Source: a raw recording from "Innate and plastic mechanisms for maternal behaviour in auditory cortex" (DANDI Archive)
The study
Mouse pups away from the nest emit ultrasonic distress calls, and virgin females can learn to retrieve them while co-housed with a mother and litter. The authors imaged calcium in excitatory or inhibitory neurons of female auditory cortex during tones, recorded pup calls and calls morphed in tempo, to ask how much sensitivity to calls is innate and how experience and oxytocin shape it.

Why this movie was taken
It is one of many recordings, not chosen for what it shows, and may be uneventful. NV32 (C57BL/6) was imaged before co-housing, at first retrieval, and 24 and 48 h later; this is the 48 h session. Prototypical calls (most common interval between syllables) were played; sound times are not stored. In vivo two-photon imaging of excitatory neurons; a cell brightens as calcium rises with firing. The indicator is not named. One grey panel, 230 frames, 0.256 s apart (0 to 58.62 s), from raw frames 363-596 of 1220. Running mean of 5 frames (1.3 s) and 1.1 px smoothing blur brief events; fine flickering grain is photon noise. Contrast is fixed within the movie; motion and bleaching are uncorrected. Scale unknown; the picture may be rotated or mirrored.

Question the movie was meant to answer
Do excitatory neurons change brightness while prototypical pup calls are played, and if so which ones, when and how strongly?

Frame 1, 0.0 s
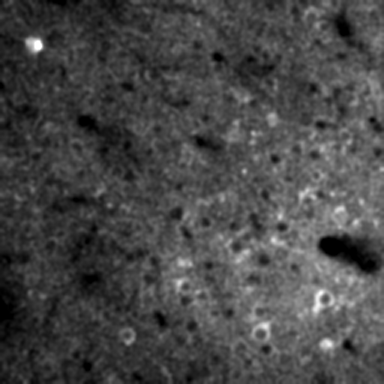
Excitatory neurons of the auditory cortex turn sound into sparse spiking: input reaching them from the thalamus and from other cortical cells depolarises them, spikes open voltage-gated calcium channels, and the indicator brightens as calcium enters, then fades over the following second or so as pumps clear it. In other recordings from this area, most such cells stay quiet during any given sound, held down by local inhibitory interneurons. This virgin female has been retrieving pups for about two days, so the question is which cells prototypical calls now drive.

At the start, the network looks mostly at rest. A few somata stand out as rings, because the indicator fills their cytoplasm but is kept out of the nucleus; two below the large vessel each taper into what is probably the base of a dendrite. Most other cells barely rise above the neuropil, the mesh of labelled dendrites and axons that gives the diffuse glow. The small dark discs are probably unlabelled somata or nuclei of dim cells, and the elongated dark gaps are blood vessels, whose plasma carries no indicator. Two compact bodies are filled throughout, one far from the vessel and very bright; they could be active, or overloaded with indicator and unhealthy. One frame cannot separate firing from expression level.

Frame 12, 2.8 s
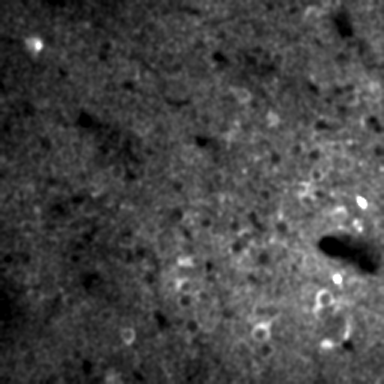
Calcium rises sharply in a few compact structures around the large vessel, while the ring-shaped somata show no clear rise. From about 1.8 s, one spot on each side of the vessel brightens and then saturates, both reaching half height near 2.0 s. A thin curved process near the lower filled body rises with them from about 2.0 s, and so, from 2.0 to 2.3 s, does one of two fainter spots beside the upper one. The other faint spot was already glowing at about 1 s, so it does not simply follow this surge. The spots are smaller than the somata and fill solidly, with no dark nucleus, so they are probably dendrites cut across, with the curved process a dendrite caught lengthwise.

Spikes travelling back into dendrites, or local dendritic calcium spikes, could raise calcium this way. The near-synchrony suggests branches of one neuron whose soma lies outside this plane, or a few neurons sharing input. The 1.3 s averaging blurs their order. A small focus shift could reveal some processes, but the steady rings argue against it for the brightest spots. A call may have driven this, but spontaneous firing would look the same.

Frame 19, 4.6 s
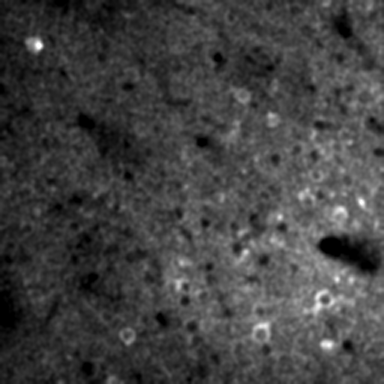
The calcium surge around the large vessel is subsiding, as expected if firing has stopped and pumps and exchangers are clearing calcium. The thin curved process is lost first, by about 3.6 s, and the fainter pair by about 4.1 s. The two brightest spots fade more gradually: the lower is only a small dot by 4.6 s, the upper still stands out. Thin dendrites have more membrane per volume and can clear calcium faster, which may explain the order, though saturation hides the start of decay in the brightest two.

Some of this is probably focus drift. Over the same interval, the dim soma above the vessel turns from a cap into a fuller ring, the dendrite stub on a soma below it thins, and the outlines of other cells change. My earlier use of the steady rings against a focus shift was therefore too confident. The large transient in the two main spots still looks like calcium, but the curved process may simply have left the plane. No soma shows a clear calcium response.

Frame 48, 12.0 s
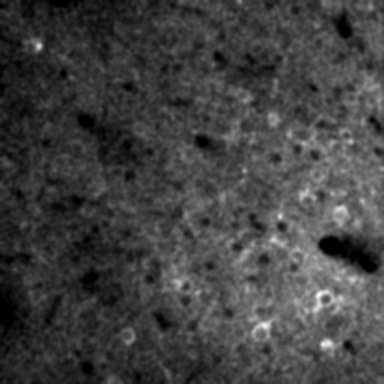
The very bright filled body far from the large vessel now looks like a neuron that fires in bursts. Its calcium signal falls from 4.6 s, nears background by about 8.2 s, stays low through 10.8 s and is partly back at 12.0 s. Constantly high expression would not do this, so my suggestion that it was overloaded and unhealthy is weakened for this cell; the other filled body stays bright, so the question remains open there. A second, smaller cell nearby brightens at 5.4 to 5.9 s and has mostly faded by 7.2 s, probably a brief burst.

Beside the large vessel, the two dendrite-like spots fire up again as a pair. At 5.6 s the lower one is lost in the neuropil and the upper one has partly faded; both climb from 5.9 s, peak at 6.7 to 6.9 s and are half gone by 7.7 s. This joint rebound suggests renewed firing rather than one smooth decay, and supports branches of one neuron or a shared input.

The main ring-shaped somata show no comparable rise. A flat-edged body among dim cells brightens near 6.2 s and fades by about 9 s, in step with a soma at the edge of the field, so focus drift probably carries both through the plane. Scattered, differently timed activity fits spontaneous firing or selective call responses; without sound times, neither can be assigned.

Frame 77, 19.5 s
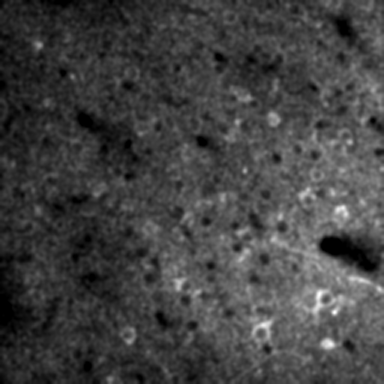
The bursting neuron far from the large vessel goes through another calcium cycle: it peaks near 13.3 s, is clearly lower by 14.6 s and is close to background at 15.9 to 16.9 s. A small rebound at 18.2 s is already weakening at 19.5 s. Repeated rises of unequal size fit bursts with different numbers of spikes, with calcium cleared between them. The other filled body stays bright, so it still gives no evidence of firing.

Near the large vessel, a long, thin neurite becomes visible. Only a faint stretch shows at 16.9 and 18.2 s, but by 19.5 s it can be followed past the vessel and is brightest on the far side. Another fine, arched process appears below the ring-shaped somata. These are axons or thin dendrites, and spikes spreading along them could raise calcium over such lengths. A focus change could also bring them into view, since a small ring beside the vessel has faded from the plane. The main ring-shaped somata still show no clear rise.

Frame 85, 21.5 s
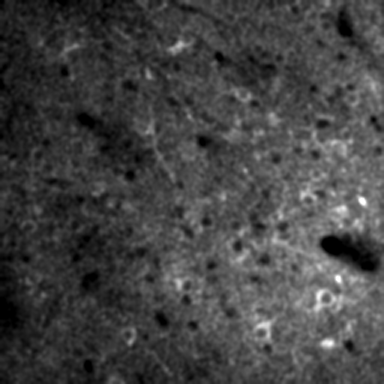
A second joint calcium rise, or a brief shift of the imaging plane, brings up structures across the field at once. From about 21.2 s, compact spots flank the large vessel and become intense by 21.5 s, in much the same arrangement as the earlier pair. If they are the same dendrites, repeated co-activation strengthens the idea of one parent neuron or shared input. Far from the vessel, a branched process, a shorter one near the bursting neuron and a long thin neurite appear almost simultaneously.

A movement of the brain could expose all of these. The lower filled body flattens and a rounded soma far above the vessel loses its outline, so the plane has probably shifted. Movement and firing can also coincide if the animal is awake and aroused.

Before this, activity was subsiding. The neurite's bright far stretch is lost by about 20.2 s, while its fainter part persists, and the bursting neuron fades to background by about 20.5 s. The main ring-shaped somata again show no clear calcium rise.

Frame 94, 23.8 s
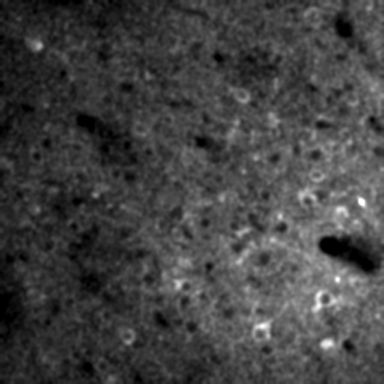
The brief joint event ends mostly as a shift of the imaging plane would, rather than as slow calcium clearance. The fine processes sharpen together until about 22.3 s, and nearly all are lost between 22.5 and 23.6 s. Meanwhile the lower filled body rounds up again and small ring-shaped somata appear elsewhere. A faint ring replaces the fork of the branched process, so that process may be a dendrite or axon of this cell, passing just above or below its soma.

The spots flanking the large vessel behave differently. They outlast the neurites, the lower shrinking to a dot by 23.6 s while the upper stays bright, much as in the first episode. Yet the surrounding tissue does not look the same in the two episodes, so a return to one displaced plane does not explain why the spots brighten as a pair. A real calcium rise with slower clearance fits better, and keeps shared input or a shared parent neuron likely, though the shift may have added to their brightness here.

The bursting neuron brightens again from about 22.5 s, is clear at 23.0 s and peaks near 23.3 s before slipping back by 23.8 s. It was dark before the shift, so a new burst is likely, though refocusing may contribute. The main ring-shaped somata still show no clear response.

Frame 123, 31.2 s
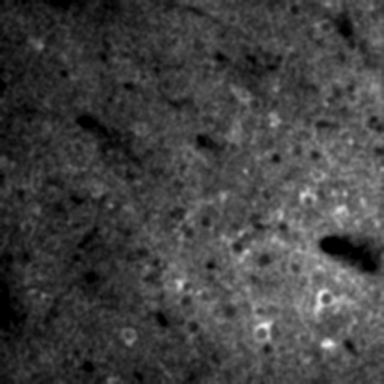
The bursting neuron far from the large vessel completes its fullest calcium cycle since the one at 13.3 s. Its signal does not climb smoothly: after the small burst at 23.3 s it rises to a first peak at about 25.3 s, dips, and climbs again to a saturating peak near 27.4 s. It then falls by 28.7 s and is close to background at 31.2 s. Steps with partial falls between them suggest separate bursts, each adding calcium before the last load has been cleared. A short, thin process below the soma lights up at the 27.4 s peak and had shown faintly at the 13.3 s peak, so it is probably this cell's dendrite filling with calcium. Several ring-shaped somata elsewhere hold their outlines until 29.9 s, so most of the fall is probably calcium clearance. Some of those rings blur by 31.2 s, and a focus shift may add to the last step.

The two spots flanking the large vessel shrink together and are essentially gone by 27.6 s, earlier than those rings blur, which favours a calcium component in them. The thin neurite beside the vessel becomes clearest at 28.7 s, then fades; firing or a slight focus change could do this.

The main ring-shaped somata stay steady. One cell cycling on its own fits spontaneous or selective firing, and does not show a call response.

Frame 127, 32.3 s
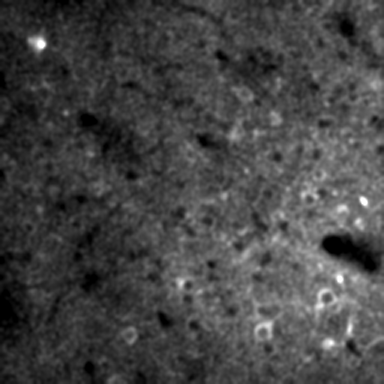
The bursting neuron far from the large vessel and the two dendrite-like spots flanking that vessel brighten together. The neuron begins at 31.5 to 31.7 s, both spots begin to climb at about 31.7 s, and all three are intense by 32.3 s. A sudden calcium jump would appear as a ramp about this long after the 1.3 s averaging. Unlike the stepwise rise to 27.4 s, this could be one tight burst in the neuron, and the small lag to the spots is unreliable.

Movement accompanies the rise, and is the strongest so far: the whole field slips slightly, and the tissue begins to resemble the displaced plane of about 22 s. A curved process near the lower filled body is seen just before the spots, the elongated vessel near the bursting neuron changes outline, and a ring above the large vessel dims. Refocusing is therefore a likely contributor here. A short straight process beside the filled body brightens with the spots. It lies where a process lit during the episodes at 2.8 and 22 s, so it may be another branch of the same neuron. Shared arousal or a call could also explain the timing, but neither can be tested here. The main ring-shaped somata show no clear rise.

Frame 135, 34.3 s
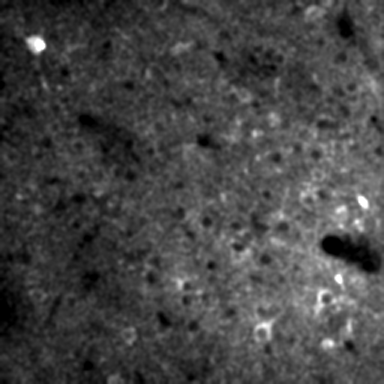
The bursting neuron far from the large vessel keeps accumulating calcium: its saturated area grows through 34.3 s instead of decaying. That makes my idea of one tight burst at the start less likely. Continued spiking, with calcium entering at least as fast as it is cleared, fits better, though more of the soma moving into focus could also enlarge it. The faint short process below it is bright again, as at its 27.4 s peak, which strengthens the case that this is its dendrite.

The two spots flanking the large vessel also stay intense. The upper one enlarges and the lower gains a short tail, as expected if an obliquely cut dendrite is filling with calcium or entering the plane further. The curved process near the lower filled body is lost by about 33.3 s. The short straight one stays strong until about 33.8 s and has only begun to fade by 34.3 s, so it keeps closer company with the spots than the curved process does.

The plane is still drifting: a rounded soma appears far above the vessel, and one main ring-shaped soma shows a clearer dendrite. Neither main ring brightens convincingly, so a broad call response is not evident.

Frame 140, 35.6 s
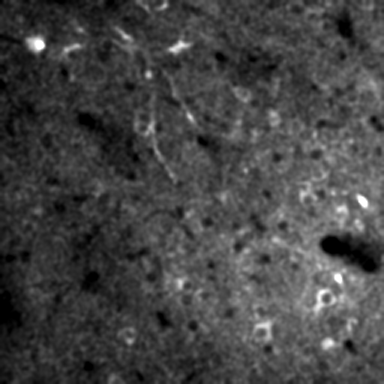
A set of fine processes between the bursting neuron and the large vessel appears together, most likely because the imaging plane has moved onto them. Two long neurites, a short process near the bursting neuron and a compact elongated body emerge from 34.6 s, are clear by 35.1 s, then hold steady. After the 1.3 s averaging, this is close to a single step. Over the same second, a rounded soma far above the vessel is lost, a main ring-shaped soma closes into a fuller ring and another loses part of its dendrite. Spikes could also fill whole neurites with calcium at once, so firing during movement remains possible.

The branched neurite now runs along the edge of a faint ring-shaped soma, so the two lie side by side; whether they belong to one cell is still unproven. A swelling on the other neurite may be an axonal varicosity, or just a thicker stretch in focus.

The bursting neuron has stopped growing brighter and dims slightly, while the spots beside the vessel persist through the shift.

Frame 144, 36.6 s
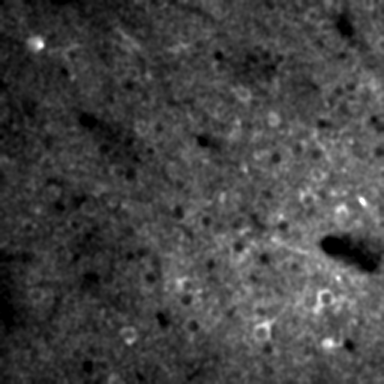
The imaging plane has most likely moved back off the fine processes, which supports my reading of their arrival as movement. Both long neurites, the short process near the bursting neuron and the compact elongated body fade together from 35.8 s and are faint or gone by 36.6 s. Calcium clearance would probably take longer in the thick body than in thin neurites, whereas one step smoothed by the 1.3 s averaging gives this shared ramp. As they fade, small dark discs and faint rings come into view nearby, and a main ring-shaped soma regains its dendrite.

The bursting neuron shrinks to a dimmer body with one bright edge. Its dimming began before this shift, so calcium is probably being cleared as firing slows, with defocus adding to the loss. The spots flanking the large vessel also shrink, the lower to a dot first, as in earlier episodes; clearance and refocusing cannot be separated there. The main ring-shaped somata do not brighten, so there is still no sign of a broad call response.

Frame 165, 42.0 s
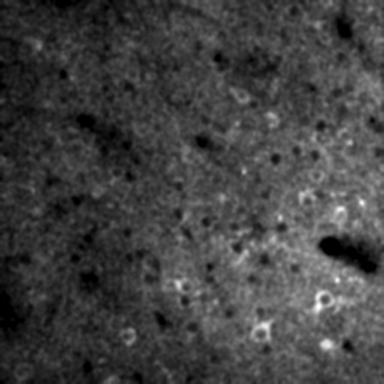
The two dendrite-like spots flanking the large vessel probably have another brief calcium rise, this time without the bursting neuron. They are small at 37.1 to 37.4 s, swell and brighten together by 38.4 s, then decline over the next two seconds until both are nearly lost at about 40.4 to 40.7 s. They then brighten weakly together, and both are small dots at 42.0 s, so the pair shares small rises as well as large ones. The bursting neuron fades throughout the main rise and is near background by 38.4 to 39.4 s, as expected if it has stopped firing and is clearing calcium. The joint rise near 32 s therefore need not mean a lasting functional link, whereas the two spots still behave as a pair.

The plane also shifts slightly. The compact elongated body seen at 35.6 s returns faintly, strongest near 39.2 s, without the full set of long neurites, and a soma at the edge of the field comes and goes with it. The spots are already bright and beginning to decline by then, so this partial shift probably adds to their rise rather than causing it. The thin neurite beside the vessel is lost around 38.4 s, reappears at 40.2 to 41.0 s and fades again. The main ring-shaped somata stay steady, so the paired activity still cannot be called a response to calls.

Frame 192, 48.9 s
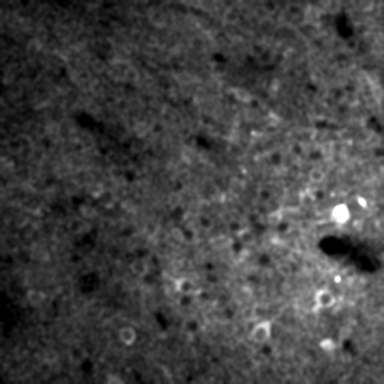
The ring-shaped soma just above the large vessel fires strongly, the first clear calcium rise in one of these ring cells. It is a dim ring or cap through 48.1 s and saturated by 48.9 s. Its dark nucleus disappears, probably because saturated, blurred cytoplasmic signal covers it. Faint parallel processes extend from its side, possibly its neurites filling with calcium. Some drift accompanies this, since rings farther away smear, but the soma was already in plane and nearby rings persist, so refocusing alone is unlikely.

The two spots flanking the vessel brighten together between 45.8 and 46.6 s and peak near 47.4 s. They are already declining when the ring cell starts to rise at 48.4 s, although both stay bright at 48.9 s. With onsets about two seconds apart, this cell is unlikely to be their parent, though it could share later input.

The bursting neuron far from the vessel shows a weaker rise, reaching a plateau from about 43.3 to 45.3 s and fading by 46.6 s. The two main rings below the vessel stay steady; with no sound times, the new burst could be call-driven or spontaneous.

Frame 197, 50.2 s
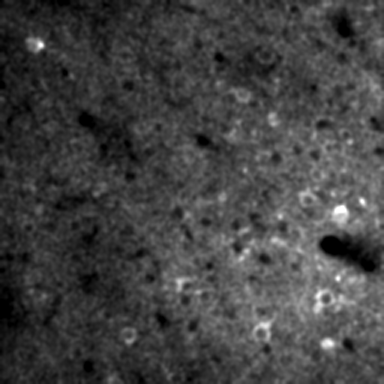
The ring-shaped soma just above the large vessel has probably slowed or stopped firing and is clearing its calcium. It stays saturated until about 49.7 s, then dims from the vessel side, leaving a bright cap by 50.2 s much like its shape before the burst. Saturation hides when the decay began. Its parallel processes are already fading by 49.7 s, as thin neurites with rapid clearance might, but the plane is drifting too: a neighbouring ring sharpens and faint rings appear farther away.

The two spots flanking the vessel had been declining, but they hold a plateau through 49.7 s while the ring cell is saturated, and only then fall to small dots by 50.2 s. Renewed firing in their parent at the same time as the ring cell, perhaps through shared input, could hold them up; a small focus change could too.

Far from the vessel, the bursting neuron starts another calcium rise. It is barely detectable at 49.4 s, visible at 49.7 s and brightest along one edge by 50.2 s. Focus may contribute, but its rise as the ring cell declines suggests separately timed bursts rather than one synchronous volley. The two main rings below the vessel remain steady, so a broad call response is still not evident.

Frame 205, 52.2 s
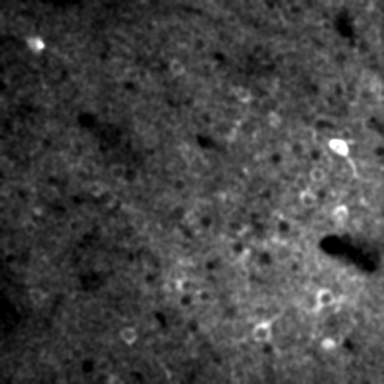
A second soma above the large vessel, farther from it than the ring cell that fired earlier, now has a very large calcium rise, probably from a strong burst of spikes. It cannot be distinguished from the neuropil at 51.5 s, yet is saturated by 52.0 s apart from a small dim centre, probably its nucleus. Even after the 1.3 s averaging it saturates within two frames, so the underlying jump must be large. A thin, curved neurite, either a dendrite or the axon, lights up with it, as expected if spikes open calcium channels there too. A faint ring emerges far from the vessel and one main ring's dendrite lengthens, so some drift occurs, but nearby somata hold their outlines, which favours firing.

The earlier ring cell keeps clearing calcium, and its dark nucleus shows again. The paired spots are gone by about 51.5 s, before this rise, while the bursting neuron stays bright. Active cells are thus changing one by one; a call could have triggered this burst, but no broad response appears.

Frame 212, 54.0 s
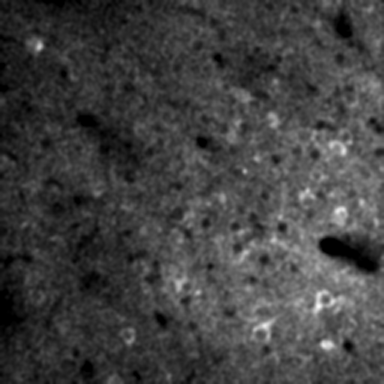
The second soma above the large vessel has probably stopped firing and is clearing its calcium. It stays saturated through 52.7 s, shows a dim nucleus again by 53.2 s, and is a partial, fading ring by 54.0 s. Its curved neurite goes first, nearly lost by 53.2 s, as expected if a thin process clears calcium faster. The neurite's short appearance is little longer than the 1.3 s averaging, so its calcium rise may have been very brief, perhaps from one tight burst, though a short movement could have contributed.

Drift is present: a small ring appears beside this soma, a faint ring far from the vessel is lost, and a thin straight process emerges left of the ring cell from 53.2 s. Most nearby somata keep their outlines, so clearance still best explains the fading.

The bursting neuron dims over the same interval to one bright edge, while the earlier ring cell changes little. The two main rings remain steady, so activity is again sparse.

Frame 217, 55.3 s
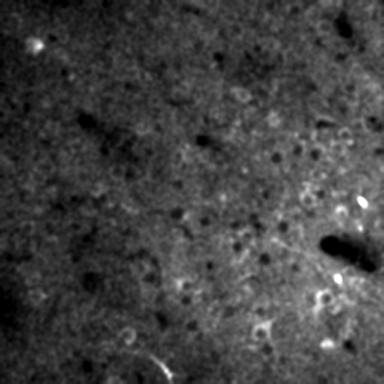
The two dendrite-like spots flanking the large vessel undergo another joint rise, most likely a large calcium influx from a shared spike burst or shared input. Neither stands out at 54.3 s; both are present at 54.5 s and saturated by 54.8 s, when a smaller spot joins between the upper one and the vessel. The recruitment of this third site resembles the first episode and fits several branches of one cell.

The bursting neuron also fires again. From its low point at 53.8 s its calcium starts back up at 54.0 s, before the spots, peaks near 55.0 s and is slipping back by 55.3 s. Its earlier start and earlier peak suggest it overlaps with the paired processes rather than driving them.

A curved neurite near the small ring-shaped soma, far from the vessel, emerges at about 54.3 s and by 55.3 s can be followed farther toward that soma. The same stretch showed more faintly near 13 s, then without the spots. Its small lead depends on brightness thresholds and averaging, so it does not show who fired first, nor that it belongs to that cell.

Drift contributes: the straight process near the ring cell disappears as the thin neurite beside the vessel sharpens. The second soma is lost, through clearance and perhaps defocus. The main rings change little, so activation remains selective.

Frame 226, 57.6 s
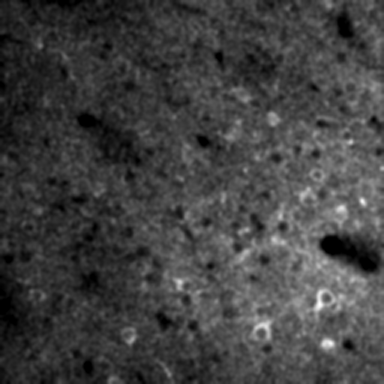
Firing has probably paused in the paired processes and the bursting neuron, and their calcium is being cleared. Beside the large vessel, the small third spot is lost by about 56.1 s. The lower main spot shrinks to a dot by 56.8 s and is gone by 57.3 s, while the upper one is still a small bright dot at 57.6 s. This repeats the order of earlier episodes, as expected if the upper site starts with more calcium or clears it more slowly. The bursting neuron fades steadily, nearing background by 57.3 s.

The curved neurite stays bright through 56.3 s, then drops sharply by 56.8 s. A small ring appears above the vessel as this happens, and the main rings close into fuller outlines, so defocus probably adds to clearance there. The small ring-shaped soma near that neurite gains a brighter edge, but with the plane moving this is not clear firing. The main rings show no convincing calcium rise, and activity is again sparse.

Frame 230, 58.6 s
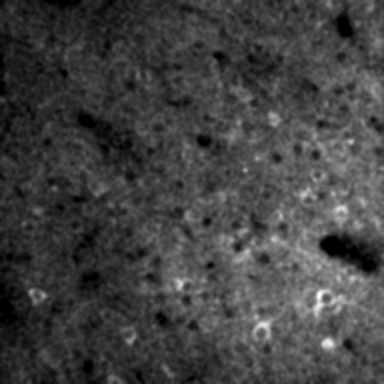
Calcium clearance appears to finish in the upper of the paired processes beside the large vessel: its dot shrinks through 58.1 s and is essentially lost by 58.4 s, about a second after its partner. Neither rekindles, so firing there has probably stopped.

The plane is moving as well. The thin neurite beside the vessel sharpens from 58.1 s, the ring cell above the vessel changes from a filled cap to a more open ring, and a small process or ring emerges beside one main ring-shaped soma. The curved neurite keeps fading.

Far from the vessel, beyond the small ring-shaped soma, another soma brightens from a faint ring at 58.1 s to a clear, angular outline at 58.6 s. This could be the start of firing, but its shape changes too, so refocusing may explain it, and the movie ends before any decay.

Over the whole recording, a few neurons and processes were active at different times, while the two main rings never clearly responded. Without sound times, call-driven and spontaneous activity cannot be separated.

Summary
Excitatory cortical neurons turn synaptic input into spikes. Spikes admit calcium, which brightens the indicator, and pumps then clear it over a second or more. Here activity was sparse, with active cells and processes following different time courses. One neuron far from the large vessel rose and fell repeatedly: it was bright at the start, dark by 8.2 s, and peaked again near 13.3, 27.4 and 34.6 s, with weaker rises near 18, 44, 51 to 52 and 55 s. A short process below it lit up at its strongest peaks and is probably its dendrite. Two dendrite-like spots flanking the vessel brightened together near 2.8, 6.8, 21.5, 32, 38.4, 46 and 55 s, and weakly near 42 to 44 s; the lower usually faded first. Two somata above the vessel each had one strong rise, saturating by 48.9 and 52.0 s. The two main ring-shaped somata below the vessel stayed steady, as did one filled body. The brain also moved: fine processes at 21.5 and 35.6 s came and went mostly because the imaging plane shifted, so some brightening is refocusing rather than firing.

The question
The movie answers this partly. Some excitatory neurons clearly change brightness during the recording, but it cannot show that calls caused the changes. The strongest somatic evidence is the ring cell above the vessel (dim at 48.1 s, saturated at 48.9 s, declining by 50.2 s), its neighbour (51.5 to 54.0 s), and the bursting neuron (bright at 0.0 and 35.6 s, absent at 21.5 and 58.6 s). The paired spots also change. Movement contributes near 21.5 s and from 32 to 36 s, but the tissue around them does not return to that plane in most other episodes, so calcium is the likelier main cause. Strength can only be called large, because several signals saturate. The main rings show no clear response at 0.0, 21.5, 35.6, 50.2 or 58.6 s. Without sound times, call-driven and spontaneous firing look alike.

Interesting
1. The paired spots repeatedly brighten together, reach half height in the same frame in the large, well-separated episodes, and fade in similar order. A small third spot and a thin process beside the filled body recur with several of these episodes. They may be branches of one neuron, or separate cells sharing input. I am confident of the pairing and moderately confident that it is calcium, but unsure whether one cell is responsible. Volumetric imaging with a structural marker, followed by tracing, would test this.

2. The bursting neuron cycles over many seconds, sometimes climbing in steps (23.3, 25.3 and 27.4 s), without the paired spots always joining. This could be intrinsic excitability, changing network state, or strong call selectivity. I am fairly confident that its calcium cycles, and unsure why. Silent periods, sound-aligned trials and targeted electrical recording would separate these.

3. At 21.5 and 35.6 s the same fine processes appear while the paired spots are bright, and one of them returns faintly near 39 s. The brain may return to the same displaced position during animal movement, and arousal could raise firing at the same time. I am confident about the shift, but the arousal link is a guess. A calcium-insensitive second label, with pupil and body tracking, would test it.

